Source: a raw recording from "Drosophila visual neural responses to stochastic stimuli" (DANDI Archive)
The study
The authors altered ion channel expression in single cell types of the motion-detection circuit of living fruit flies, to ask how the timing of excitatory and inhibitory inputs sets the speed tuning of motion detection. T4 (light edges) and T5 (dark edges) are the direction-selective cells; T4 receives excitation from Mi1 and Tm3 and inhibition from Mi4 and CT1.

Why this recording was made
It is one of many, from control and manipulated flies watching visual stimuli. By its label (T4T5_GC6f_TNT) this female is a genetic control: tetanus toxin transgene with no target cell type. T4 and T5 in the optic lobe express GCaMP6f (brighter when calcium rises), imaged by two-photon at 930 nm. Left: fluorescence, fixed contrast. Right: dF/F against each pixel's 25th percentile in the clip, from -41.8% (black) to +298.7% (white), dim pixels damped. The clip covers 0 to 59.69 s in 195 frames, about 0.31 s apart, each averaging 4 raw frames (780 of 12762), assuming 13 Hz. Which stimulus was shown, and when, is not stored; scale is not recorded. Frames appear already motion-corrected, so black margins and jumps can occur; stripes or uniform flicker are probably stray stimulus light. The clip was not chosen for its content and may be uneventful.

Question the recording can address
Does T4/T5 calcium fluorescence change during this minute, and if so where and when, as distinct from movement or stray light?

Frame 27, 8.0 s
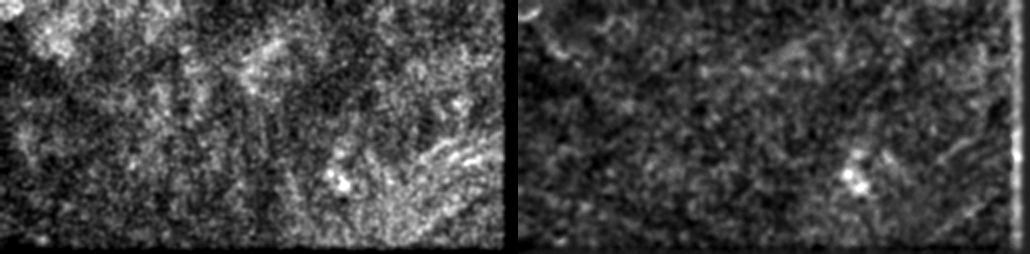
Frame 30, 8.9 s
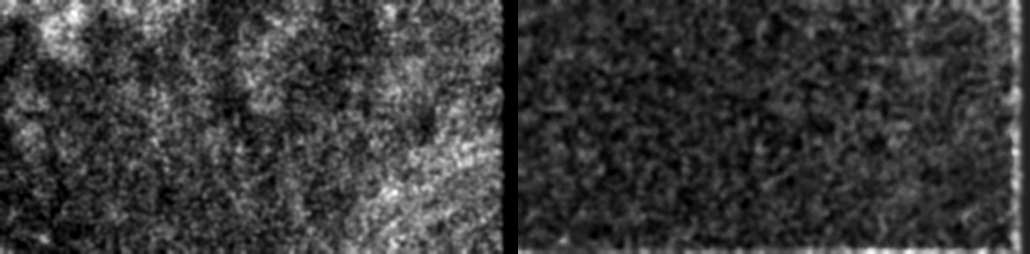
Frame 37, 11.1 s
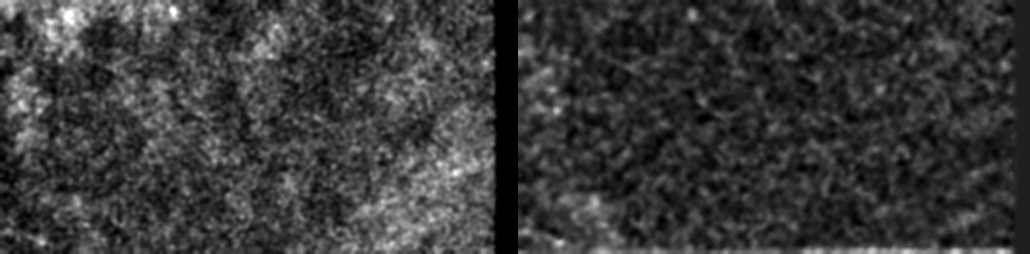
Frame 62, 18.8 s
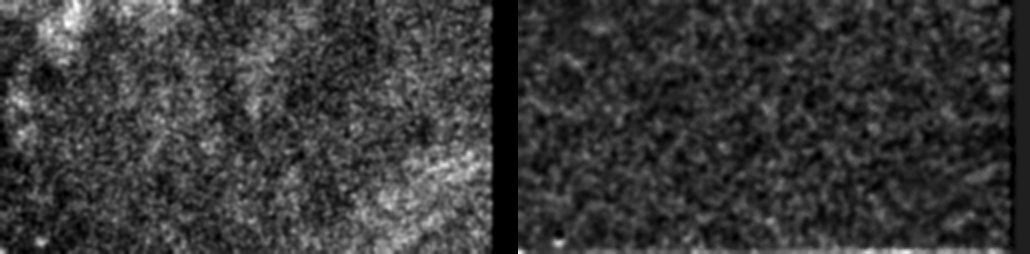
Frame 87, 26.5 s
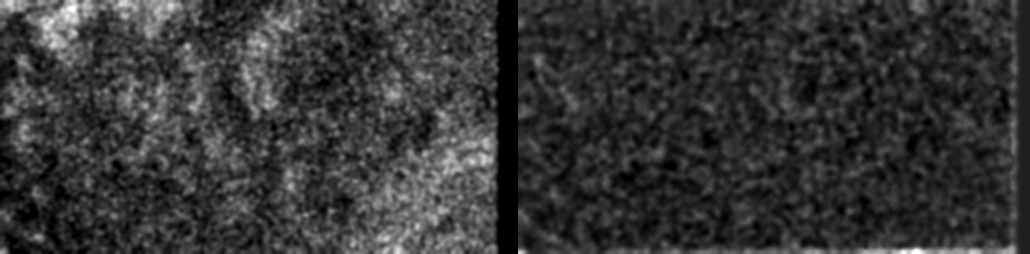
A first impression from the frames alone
The same cluster fires three times exactly 79 frames apart. Seen: the cluster lights in frames 27, 106 and 185, both intervals being 79 clip frames (24.3 s if the scan rate is 13 Hz). It is reduced to a residue or less within about 0.6 s each time. It is absent half a cycle later (about 20 and 44.5 s), so a stimulus that simply recurred every 12.15 s would not explain it. The notes report activity at similar times in another control fly. Inference: strict time-locking to a repeated stimulus sequence, with selectivity for one part of it. Single-frame precision over two intervals is hard to get from random refocusing, but motion locked to the same stimulus is not excluded.

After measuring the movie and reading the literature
One fibre patch brightens three times, 24 seconds apart
In one control fly the same small patch of motion-sensing nerve fibres brightened three times about 24 seconds apart, probably because a repeating visual stimulus crossed its spot in view, but the brain also shifted sideways each time and the stimulus record is missing.

T4 and T5 cells are local motion detectors, so a cluster of their processes should brighten whenever a suitable feature crosses its small piece of visual space. What has to be asked here is whether the recurrence is real, and whether vision or movement caused it.

First, what could not be tested: there is no stimulus log, the other 94% of the recording is not available, and the source paper could not be opened. Cause is therefore inferred.

The recurrence is real. In one fly, 3 of 3 strong events of the cluster fall at frames 27, 106 and 185, 111-158% above baseline against 9% scatter, 79 +/- 1 frames apart, and it is quiet at both half-cycles. A scan of 75 lags finds 374 triple coincidences at lag 79 and at most 6 away from 78-82. The cluster was chosen because it repeats, but recurrence at 79 over the whole movie beats block permutation (p=0.001, cluster included). It is not universal: 11 of 39 activity peaks recur at +79, and 22 of 27 peaks from frames 80-115 do not.

Evidence for a stimulus is moderate. An ordered sequence of spots accompanies 2 of 3 events, not the third. Of five other flies, one repeats at 79 frames, one at 158 and two only at 40; one does not. These fit a 12/24 s timetable, but one shared 24 s repeat is not shown. In rec_15982536 bands sweep in opposite directions in different blocks, as moving edges might cause; this was judged by eye.

Movement is the serious rival. The image-edge displacement also repeats at 79 frames, accompanies 3 of 3 events, and begins 2, 1 and 0 frames before the peak; the striated bundle brightens with events 1 and 2. Yet 0 of 21 equally displaced frames elsewhere show the cluster, and it fades while displacement persists. I put stimulus-driven calcium at about 0.80 and locked movement as main cause at about 0.15; movement probably affects amplitude.

Frame averaging and baseline choice cannot produce the recurrence, which is in the raw panel.

The nearest paper opened, PMC10522332, already sorts T4/T5 regions by light and dark edges and averages over trials. Repeatable local responses are thus expected. What remains is a timing clue and a caution about displacement in one recording, not new biology. The first reader's observation stands; strict locking and selectivity are plausible but unproven.

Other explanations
1. Movement, locked to the same stimulus, brings bright processes into focus (about 0.15 as main cause; contribution to amplitude likely). For: displacement at 3 of 3 events, starting 2, 1 and 0 frames before the peak; striated bundle brightens with events 1 and 2; focus correlation at frame 27 is at the 12th percentile. Against: 0 of 21 other displaced frames are bright, though they may differ in depth; displacement stays high (10 px at frame 29) after the signal has gone; strong sites at frames 117, 157, 173 light at displacement -4, -3, -1 px.
2. Spontaneous activity with chance spacing (about 0.04). The cluster was chosen because it repeats, so its own regularity is selected; but lag-79 recurrence over the whole movie has block-permutation p=0.001, which includes the cluster.
3. Stray stimulus light (about 0.01): compact blob, no stripes; global mean is ordinary at 106 and 185, raised at 27.
4. Repeated frames: excluded; frames 27 and 106 differ as much as unrelated frames.

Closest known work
Nearest opened: PMC10522332 (Methods read). Same: two-photon calcium imaging of T4/T5 at 930 nm, 6-13 Hz; ROIs classed by responses to light vs dark edges and averaged over trials, so repeatable stimulus-driven responses are taken for granted. Differs: no single cluster, no 24.3 s interval. Left as new: only the interval in this recording and the co-locked displacement, neither a biological finding.
PMC5047565 (passages): T4/T5 terminals imaged with moving bars, full and local field; differs in protocol, no repeat timing.
PMC8371135 (passages): local T5 receptive fields mapped with bars; same principle of confined responses, different question.
PMC5582866 (abstract only): ON/OFF and four directional subtypes.

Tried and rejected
Whole-field activity autocorrelation (top lags 168, 129) does not show 79. Folding is best at 79 (0.38) but 72-78 score 0.28-0.35. Outside the cluster, exact-lag coincidence at 79 is 91 px against 368 at 40, and a circular-roll null for 79 was not beaten (10 vs 95th percentile 45.6). Half-cycle recurrence in the main movie is weak (p=0.033), 158 is not significant (p=0.072). Onset-pair counts without a null made rec_15982536 look like a 79-frame repeat; the permutation test does not support that, and I withdraw it.
Could processing have made it? Averaging 4 raw frames limits timing to 0.31 s but cannot create a 316-raw-frame recurrence; the baseline step cannot either, since the raw panel shows it. Motion correction shifted frames at the events and could alter amplitude. The excerpt (780 of 12762 raw frames, one plane) limits the evidence to two intervals.

